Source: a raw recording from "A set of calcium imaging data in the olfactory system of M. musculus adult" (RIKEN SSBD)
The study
In vivo two-photon GCaMP imaging of sensory neurons, their axon terminals in olfactory bulb glomeruli, and mitral/tufted cells, comparing activity during nasal airflow and during odors at several dilutions.

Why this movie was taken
It is one trial of a concentration series with octylamine and 'Pna' (probably phenethylamine) in a tracheotomized mouse. The caption calls it a blank (no odor), inferred from a file name. Mitral/tufted cells carry GCaMP3 (brighter when calcium rises); that these are dendrites in glomeruli is inferred. Artificial sniffing, one cycle per 0.6 s, is also inferred. Both panels show the same 509 x 24 µm strip, 0.66 µm per pixel. Top: fluorescence in gray. Bottom: dF/F against the mean of 37-42 s (black no change; red, yellow, white increases; blue, cyan decreases). There are 377 frames, 0.106 s apart, each the mean of 3 scans, covering 37.0 to 76.9 s of a 77 s recording. Stimulus times are unknown and no breathing trace exists. Motion and bleaching are uncorrected, so movement or drift can also colour the lower panel. The strip was not chosen for what it shows.

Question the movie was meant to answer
Without odor, does mitral/tufted cell fluorescence change during artificial sniffing, and if so where, when and in which direction?

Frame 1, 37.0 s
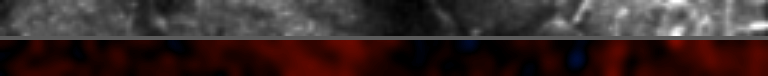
Mitral and tufted cells, the output neurons of the olfactory bulb, each send a primary dendrite into a glomerulus, where axons of sensory neurons sharing one odorant receptor excite it. Periglomerular and other local interneurons shape that drive with inhibition, so output cells can be excited or suppressed. In other work, airflow alone can activate some sensory neurons mechanically, and mitral/tufted cells also fire spontaneously. This presumed blank therefore asks what the circuit does without odor, while the tracheotomy lets the experimenter control nasal airflow separately from breathing.

GCaMP3 shows finely textured patches separated by darker gaps, probably dendritic tufts of several glomeruli with poorly labelled tissue or vessels between them; the bright strands and spots in the patch at one end are probably thicker dendrites or cell bodies. The cells are near their reference calcium level. Fluorescence is only weakly above the 37-42 s mean, most clearly in the tuft region beside the central dark gap and in the brightest patch, while the dim patch between them is almost unchanged. Because this frame belongs to the reference period, the slight excess could be spontaneous or sniff-related calcium, or early bleaching or drift. One frame cannot show a response to airflow.

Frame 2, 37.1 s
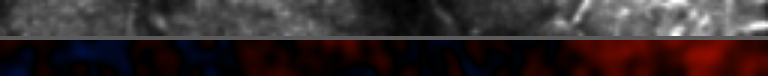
The tufts show no established calcium response over this 0.1 s. The region beside the central dark gap loses most of its weak fluorescence excess, from about 15% to 3% above reference, and the tufts at the far end from the brightest patch dip slightly below reference in places. The brightest patch stays above reference and rises a little, from about 8% to 13%.

Mitral/tufted tufts in different glomeruli can diverge like this, because each receives its own receptor-specific input and local inhibition. GCaMP3 fluorescence decayed over about 0.2 s in beating heart cells [PMC4630588], and the reference is a mean rather than a calcium-free floor, so this loss within one frame is not too fast for calcium clearance. The structures in that region stay in place to within about 0.2 µm, which argues against sideways tissue movement; a small focus change remains possible.

The opposite changes weaken the earlier suggestion that uniform bleaching explains the excess. Sniff coupling would require repetition near the inferred 0.6 s cycle.

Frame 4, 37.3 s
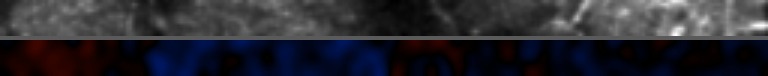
The mitral/tufted tufts now diverge glomerulus by glomerulus, though only weakly. The brightest patch loses its excess in two graded steps and returns to about reference, a course that could be the tail of a small spontaneous or sniff-driven calcium rise and that suits GCaMP3's decay over a few tenths of a second. The tufts between the two dark gaps fall about 7% below reference and stay there for two frames, while those at the far end dip briefly and then rise slightly above it. The dim patch stays near reference.

The depressed zone roughly fills one patch and stops near its dark borders, as expected if the tufts of one glomerulus share their input and local inhibition. Below the mean need not mean inhibition; calcium may simply be lower than its average over those five seconds. The structures themselves hold their positions, so sideways movement is a poor explanation. Only half an inferred sniff cycle has been seen since recording began, so sniff coupling cannot yet be judged.

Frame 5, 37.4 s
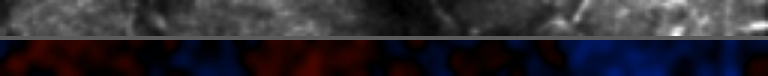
The mitral/tufted tufts reverse their weak pattern within one frame. Between the two dark gaps, the half beside the central gap goes from below reference to about 7% above it, while the other half recovers more slowly and stays faintly low. This split weakens my earlier reading of the patch as one glomerulus sharing input and inhibition; it may hold two glomeruli, although one frame of noise could also make it.

The brightest patch, which had fallen to reference, now dips about 8% below it across most of its width. Its roughly 0.3 s decline could be the falling phase of a sniff-locked calcium cycle, with excitation waning or local inhibition taking over. If so, it should rise again over the next few frames. GCaMP3's decay of a few tenths of a second would blunt such swings without erasing them at a 0.6 s cycle, and the patch's strands and spots do not shift measurably. A small focus change or noise cannot be excluded from one decline, so no airflow response is established yet.

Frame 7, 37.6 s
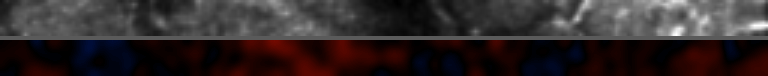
The mitral/tufted tufts in the brightest patch recover from their dip over about 0.2 s, partly at first and then to slightly above reference around the bright strands and spots. That is the rebound expected of a sniff-locked cycle. Tufts beside the central dark gap gain more signal, peak about 20% above reference at 37.5 s and then partly fade. Both regions were also above reference at 37.0-37.1 s, with the gap-side tufts leading slightly, so the spacing fits one inferred 0.6 s cycle.

The far-end tufts follow the same course slightly ahead of them, high at 37.0 s, lowest near 37.2 s, highest near 37.5 s and already back at reference now, with local dips.

In other work, mitral and tufted cells lock to different sniff phases even without odor [PMC7378796], probably through differing sensory drive and inhibition. One weak cycle cannot establish that here, and the animal's own breathing could move the tissue rhythmically, although nothing shifts visibly with this cycle. A fall in the brightest patch near 38.0 s would support a cycle.

The low half of the gap-side patch also returns to about reference, so its split gives little evidence for two glomeruli.

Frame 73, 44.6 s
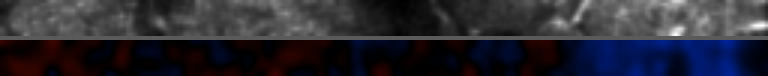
The mitral/tufted tufts have by now kept up a regular fluorescence cycle of 0.60 s for about a dozen cycles since 37 s, the inferred sniff rate. Swings are about 25% peak to trough in the tufts beside the central dark gap, 18% in the brightest patch and 13% at the far end. The dim patch, lying between the gap-side tufts and the brightest patch, swings by only 2-3%.

The order is fixed: the far-end tufts lead the gap-side tufts by about 0.1 s, and the brightest patch follows them by about 0.15 s. In the latest cycle the far end is lowest near 44.4 s and the gap-side tufts at 44.4-44.5 s, while the brightest patch peaks at 44.3 s and drops below reference by 44.6 s.

This is sniff-locked mitral/tufted calcium, probably with glomerulus-specific timing set by sensory drive and local inhibition. In other work, deodorized air passing through the nose of tracheotomized rats was enough to give mitral/tufted cells such a rhythm [PMC3027679]. Tissue sway is a poor explanation, since structures shift less than 0.1 µm with the cycle and the dim patch barely follows it; rhythmic focus change cannot be measured here.

No sustained activation appears. The mean of the gap-side tufts has sunk by several percent, and the others by about 2%, perhaps from less calcium, slow drift or bleaching.

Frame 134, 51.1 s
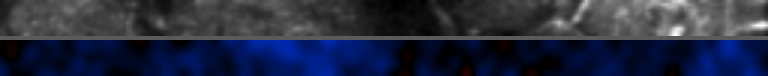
The mitral/tufted tufts still cycle at the inferred sniff rate and in the same order, around slowly falling means. The tufts beside the central dark gap start low at 50.5 s, approach reference at 50.7-50.8 s and fall again by 51.0 s. The brightest patch follows by about 0.15 s, lowest at 50.6-50.7 s, slightly above reference at 50.9 s and patchily low by 51.1 s. The far-end tufts keep leading by about 0.1 s. A lag this stable fits glomerulus-specific sniff timing, probably set by sensory drive and local inhibition.

Averaged over whole cycles, the far-end, dim, outer-gap and brightest regions have all lost about 4-6%, a shared decline that mild bleaching or slow drift could explain. The gap-side tufts have lost more, about 13%, which uniform bleaching does not explain; waning drive, stronger inhibition or a slight focus change could. The whole strip has crept sideways by a few tenths of a micrometre, and the border along the oblique strand beside the brightest patch has dimmed about 10%, so displacement probably contributes there. No sustained activation appears.

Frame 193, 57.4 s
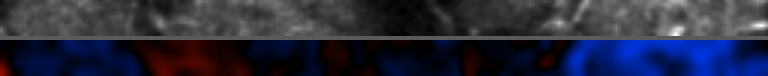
The mitral/tufted tufts of the brightest patch have dropped abruptly into a lower state while the sniff rhythm continues. Their last normal sniff peak comes at 55.1 s; the next is cut short, and from about 55.5 s the patch averages nearly 20% below reference instead of 5%, with swings about 40% smaller. The loss stops sharply at the oblique strand bordering the patch, and the dim neighbour stays near reference.

Stronger local inhibition or weaker sensory drive in one glomerulus fits this best, because the neighbouring structures do not shift at the change, though a local focus change cannot be excluded. In the odor trials of this series, responses also begin at 55-56 s, so the drop probably marks the switch to the presumed blank: a change in flow, a trace of odor or another feature of the delivery could engage inhibition.

The patch between the two gaps now differs along its length. Tufts beside the outer gap swing more strongly and rise above reference, dip below it at 57.1-57.2 s and rise again, while the central-gap side falls further and recovers, still leading the brightest patch's low by 0.1-0.15 s. This modestly revives the two-glomeruli idea. Far-end tufts remain mildly low.

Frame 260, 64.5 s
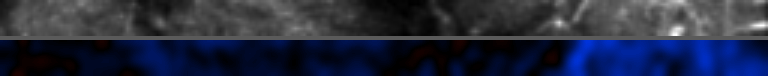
The mitral/tufted tufts of the brightest patch have returned from their low state. After about 7 s near 20% below reference, the sniff peak at 62.2-62.3 s is back above reference, and full swings resume around a mean only about 5% low. Odor responses in the other trials of this series end at about 61-62.5 s, so the depression fills the same window and was probably a transient suppression during the presumed blank delivery. Bleaching could not recover, and neighbouring structures show no matching jump in position.

The border at the oblique strand stays low throughout, suggesting lasting displacement or focus change there rather than lower calcium. The outer-gap tufts lose their excess over the same period and now average about 10% low, so they too changed with the delivery window, in the opposite direction.

The sniff cycle persists in its usual order: far-end tufts reach their low at 64.2-64.3 s, those beside the central gap at about 64.3 s, and the brightest patch, near reference at 64.1-64.2 s, sinks to its lowest by 64.5 s as the others recover. This repeatable lag fits glomerulus-specific sniff phases, probably set by sensory drive and inhibition. No sustained activation appears.

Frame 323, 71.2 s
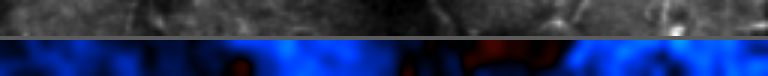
The mitral/tufted tufts lose their sniff rhythm. The 0.6 s cycle runs unchanged until 70.0 s, after some 55 cycles, then stops across the strip, and fluorescence falls instead of rebounding. Tufts beside the central dark gap sink smoothly to about 42% below reference and the brightest patch to 33%, each with a time constant near 0.3 s, close to GCaMP3 decay in other cells [PMC4630588]. The far-end tufts drop about 18%. Almost no cycling remains.

Probably the artificial sniffing has stopped, removing the airflow that had driven these cells: the rhythm also ends near 70 s in odor trials of this series, with falls in the same patches. In tracheotomized rats, the slow bulb rhythm likewise disappears when nasal airflow is off [PMC3027679]. The loss exposes calcium that sniffing had sustained between peaks as well as in the swings. More inhibition could contribute.

The dim patch rises slightly above reference from about 70.9 s, and the outer-gap half partly recovers after its first fall, so bleaching cannot explain the change. A strand in the brightest patch dims less than the tufts around it and so stands out; structures shift by only tenths of a micrometre, which makes displacement a poor main cause.

The drop spares most of the outer-gap half, favouring two glomeruli in that patch.

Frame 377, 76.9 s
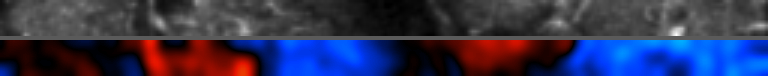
The mitral/tufted tufts end the trial in opposite states, with no sniff rhythm left. The central-gap tufts and the brightest patch stay flat, near 40% and 36% below reference, as expected of cells that depended on airflow for their calcium. The far-end tufts stay about 19% low until about 72 s, then climb back to reference by 74 s, so their loss was neither bleaching nor lasting displacement.

Other elements gain signal. The dim patch rises to about 20% above reference by 73 s. A strand bordering the outer gap brightens from about 71.5 s to some 70% above reference, and the outer-gap half rises in slow, irregular steps to about 20%. These are probably cells that become active when sniff-driven input and the inhibition it recruits fall away. Focus change is less likely: the same strand brightens within a few tenths of a second of odor onset in other trials of this series, and the same regions rise there after the rhythm ends.

One half of the patch between the gaps is therefore high and the other low, with a fixed boundary, which suggests two glomeruli with different input.

This presumed blank therefore shows strong sniff-locked calcium cycling without odor, a patch-specific suppression in the delivery window, and a collapse with selective rises when the rhythm stops. That airflow drives it is inferred, since no airflow record exists.

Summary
Mitral and tufted cells carry the olfactory bulb's output. Their tufts gather receptor-specific input in glomeruli, and local inhibition shapes it. From 37 s to 70 s their fluorescence cycles with clock-like regularity every 0.60 s, the inferred sniff rate. Swings, peak to trough, start near 25% in the gap-side tufts, 18% in the brightest patch and 13% at the far end. The far-end tufts lead the gap-side tufts by about 0.1 s, and the brightest patch follows them by about 0.15 s, throughout.

Two events interrupt this. From about 55.5 to 62 s the brightest patch falls to nearly 20% below reference, with weaker cycling, then recovers; odor responses in other trials of this series occupy the same window. At 70.0 s the rhythm stops. Gap-side tufts and the brightest patch then sink to about 42% and 35% below reference, with a time constant near 0.3 s, and stay there. The far end drops 18-20% and recovers by 74 s, while the dim patch, the outer-gap half and a strand bordering the outer gap brighten. The same arrest, falls and rises occur in three odor trials, so chance displacement is unlikely.

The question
Largely yes. Without odor, fluorescence rises and falls with every inferred sniff in the far-end, outer-gap, gap-side and brightest tufts, with patch-specific timing; the dim patch barely follows. When the rhythm ends, signal collapses in most of these tufts and rises in the dim patch and outer-gap half. In-plane movement at the sniff rate is under 0.1 µm. The swings and collapse are therefore most likely calcium that airflow had driven, as when nasal airflow alone entrains mitral/tufted cells in tracheotomized rats [PMC3027679].

The movie does not prove this. It lacks airflow times and a breathing trace, so the stop in airflow is inferred, and focus changes along the imaging axis cannot be measured. A shared loss of several percent over the trial may be bleaching or drift. The blank condition is itself inferred.

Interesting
1. The cycling tufts fall far below their own sniff troughs once the rhythm stops. Airflow may therefore sustain much of their resting calcium (fairly confident). Stopping and restarting recorded airflow at random times, with a calcium-insensitive red protein to control for movement, would test it.

2. Tuft regions keep fixed lags within the cycle. This could reflect glomerulus-specific sniff phases, or different mixtures of mitral and tufted cells, which lock to different phases without odor [PMC7378796] (timing difference confident, cause uncertain). Labelling each cell type separately and imaging sensory axons in the same glomeruli would separate these.

3. The two halves of the patch between the gaps cycle nearly in phase but end opposite, with a boundary that recurs in other trials. They are probably two glomeruli, one driven by airflow and one released when it stops (moderate confidence). A structural z-stack with mapped odor responses would locate the border, and blocking glomerular inhibition would test the release.

4. The brightest patch is suppressed for about 7 s in a presumed blank. Trace odor, a flow change or delivery through the blank line could do this (low confidence); repeat blanks with a recorded valve signal would show which.

